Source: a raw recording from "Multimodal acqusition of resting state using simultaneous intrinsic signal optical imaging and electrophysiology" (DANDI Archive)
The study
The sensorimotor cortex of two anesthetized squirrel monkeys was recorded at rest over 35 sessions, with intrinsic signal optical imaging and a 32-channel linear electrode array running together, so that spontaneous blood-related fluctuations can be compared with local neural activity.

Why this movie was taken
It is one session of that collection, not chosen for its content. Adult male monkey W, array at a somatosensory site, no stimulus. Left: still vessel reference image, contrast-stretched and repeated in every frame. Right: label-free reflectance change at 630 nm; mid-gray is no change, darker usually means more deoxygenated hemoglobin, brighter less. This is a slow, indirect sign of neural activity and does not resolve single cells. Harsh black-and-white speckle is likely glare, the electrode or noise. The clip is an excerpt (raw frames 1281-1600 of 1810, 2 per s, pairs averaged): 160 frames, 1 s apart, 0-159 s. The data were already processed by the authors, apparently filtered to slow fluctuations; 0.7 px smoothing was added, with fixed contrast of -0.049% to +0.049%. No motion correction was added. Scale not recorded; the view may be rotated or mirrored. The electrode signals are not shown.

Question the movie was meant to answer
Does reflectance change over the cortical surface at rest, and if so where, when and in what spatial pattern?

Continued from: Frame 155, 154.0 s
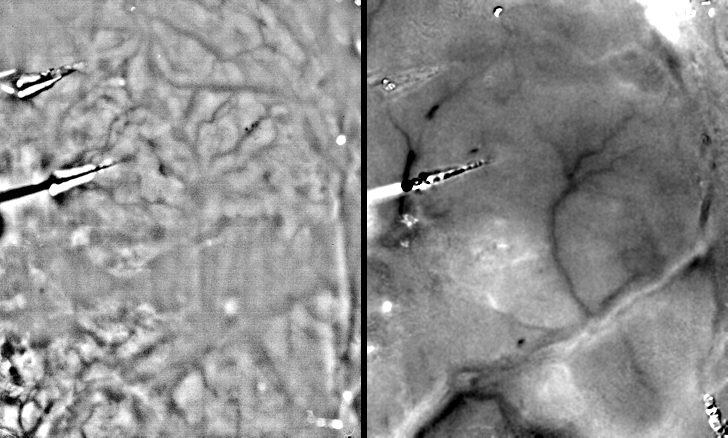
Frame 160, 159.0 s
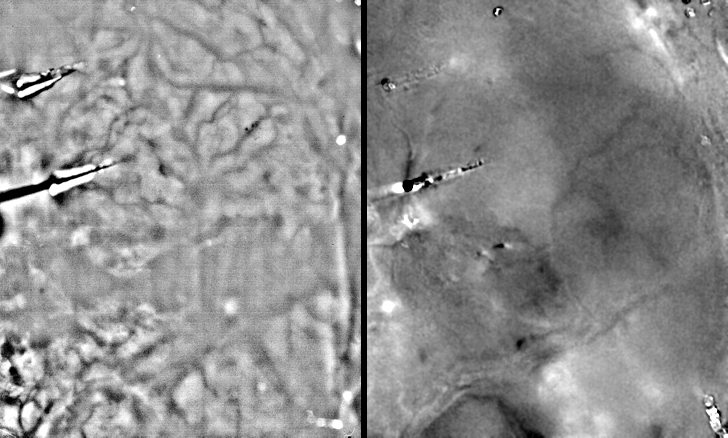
The resting cortex ends the clip still cycling: tissue below the electrode begins a sixth rise in deoxyhemoglobin or blood volume. Its rebound dims from about 154-155 s, and a patch beside the limb darkens from 157 s and deepens to 159 s. It comes some 20 s after the fifth peak, whereas earlier peaks were about 15 to 56 s apart, so this is recurrent but not clockwork.

In the crook, a small looped vessel near the trunk darkens at 155-157 s, then blurs into diffuse dark tissue by 158-159 s, probably deoxygenated capillary bed. The limb and branches nevertheless fade together from 158 s, although tissue beyond the hub also stays dark. Local drainage alone therefore cannot explain them; vessel volume or tone probably contributes, and the limb's identity stays unresolved.

Tissue at the electrode tip brightens up to the limb's course, so neighbouring beds remain out of step. Reflectance clearly changes at rest here, in territories partly bounded by vessels, but without the electrode signals its neural share is unknown. The fading trunk strands and flipped compact spot may partly reflect movement.

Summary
The cortex's capillary beds receive blood from pial arteries and drain through venules into surface veins. Arteriolar tone and local oxygen use together set how much deoxyhemoglobin remains. With no stimulus, this balance changed continually and locally. Below the electrode, deoxyhemoglobin or blood volume rose five times, peaking near 7, 36-37, 93, 107-108 and 138-139 s (the last mainly beside the limb), and was rising again at 157-159 s. Most rises cleared within about 10 s, often with a rebound past baseline, as at 49 s. The crook of the vessel tree followed another schedule, bright until about 14 s and dark at 21-27 and 65-70 s.

The tree darkened and paled repeatedly, and tended to be bright when the bed below the electrode was dark (correlation -0.6). Its changes moved from a far branch through the limb to the junction at 98-108 s, and from the branches to the limb at 118-124 s. They moved outward from the limb at 36-42 s, slightly outward at 130-138 s, and both ways from the hub at 144-149 and 150-154 s. Drainage, vessel volume and vascular tone probably all contribute, so whether the limb is vein or artery stays unresolved.

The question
Reflectance clearly changes at rest. The clearest changes are in tissue below the electrode, in the crook, beyond the trunk, and along the branching tree. The pattern combines broad patches, sometimes ending at vessels, with thin branching vessels. These alternate over seconds to tens of seconds and out of step: the limb is dark beside bright tissue at 0 and 120 s, and bright beside dark tissue at 91 s. The movie therefore answers where, when and in what pattern clearly for this excerpt, but only partly overall. The data keep almost only fluctuations of roughly 10-100 s, so faster events are missing and rebounds may be exaggerated. The field's average barely moves, so any swing shared by the whole cortex has probably been removed. Opposite changes in neighbouring beds are then partly imposed and cannot rule out a brain-wide influence. It is one session, with possible slight movement at the trunk and shaft. Without electrode signals or a second wavelength, it cannot show the neural cause or separate oxygenation from volume.

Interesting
First, signals travel along the tree in different directions: toward the junction at 98-108 s over about 8-10 s, outward at 36-42 s, and both ways from the hub near 144-154 s. This could mean carried blood alternating with conducted tone or venous filling. I am confident of the order at 98-108 s and 36-42 s, less so at 130-138 s, where the offset is only 1-2 s, and not of the cause. Averaged over the clip, the junction follows the upper limb by about 1 s, as it also does in another session of the same animal. Angiography would identify the vessels; speckle flow imaging and a hemoglobin-isosbestic wavelength would separate flow, volume and oxygenation.

Second, the trunk is the real border. Tissue on its two sides does not vary together (correlation about -0.2, against 0.7-0.8 between places on one side). The limb is a border only in some episodes, such as 104-109 and 141-142 s; at 69-71, 88 and 137 s tissue on both sides of it darkened. Recurrences below the electrode are irregular, with peaks about 15-56 s apart. Beds on either side of the trunk may have separate arteriolar control; confidence in that cause is low. Mapping arterioles while recording electrically on both sides, across unfiltered sessions, would test it.

Third, small vessels darken before or with tissue near 30 and 86-88 s, but outlast it by 1-3 s at 109-111 and 146-149 s. Venules may fill first in some cycles and drain last in others; confidence is low. Two-photon imaging of venular diameter and oxygen could decide.

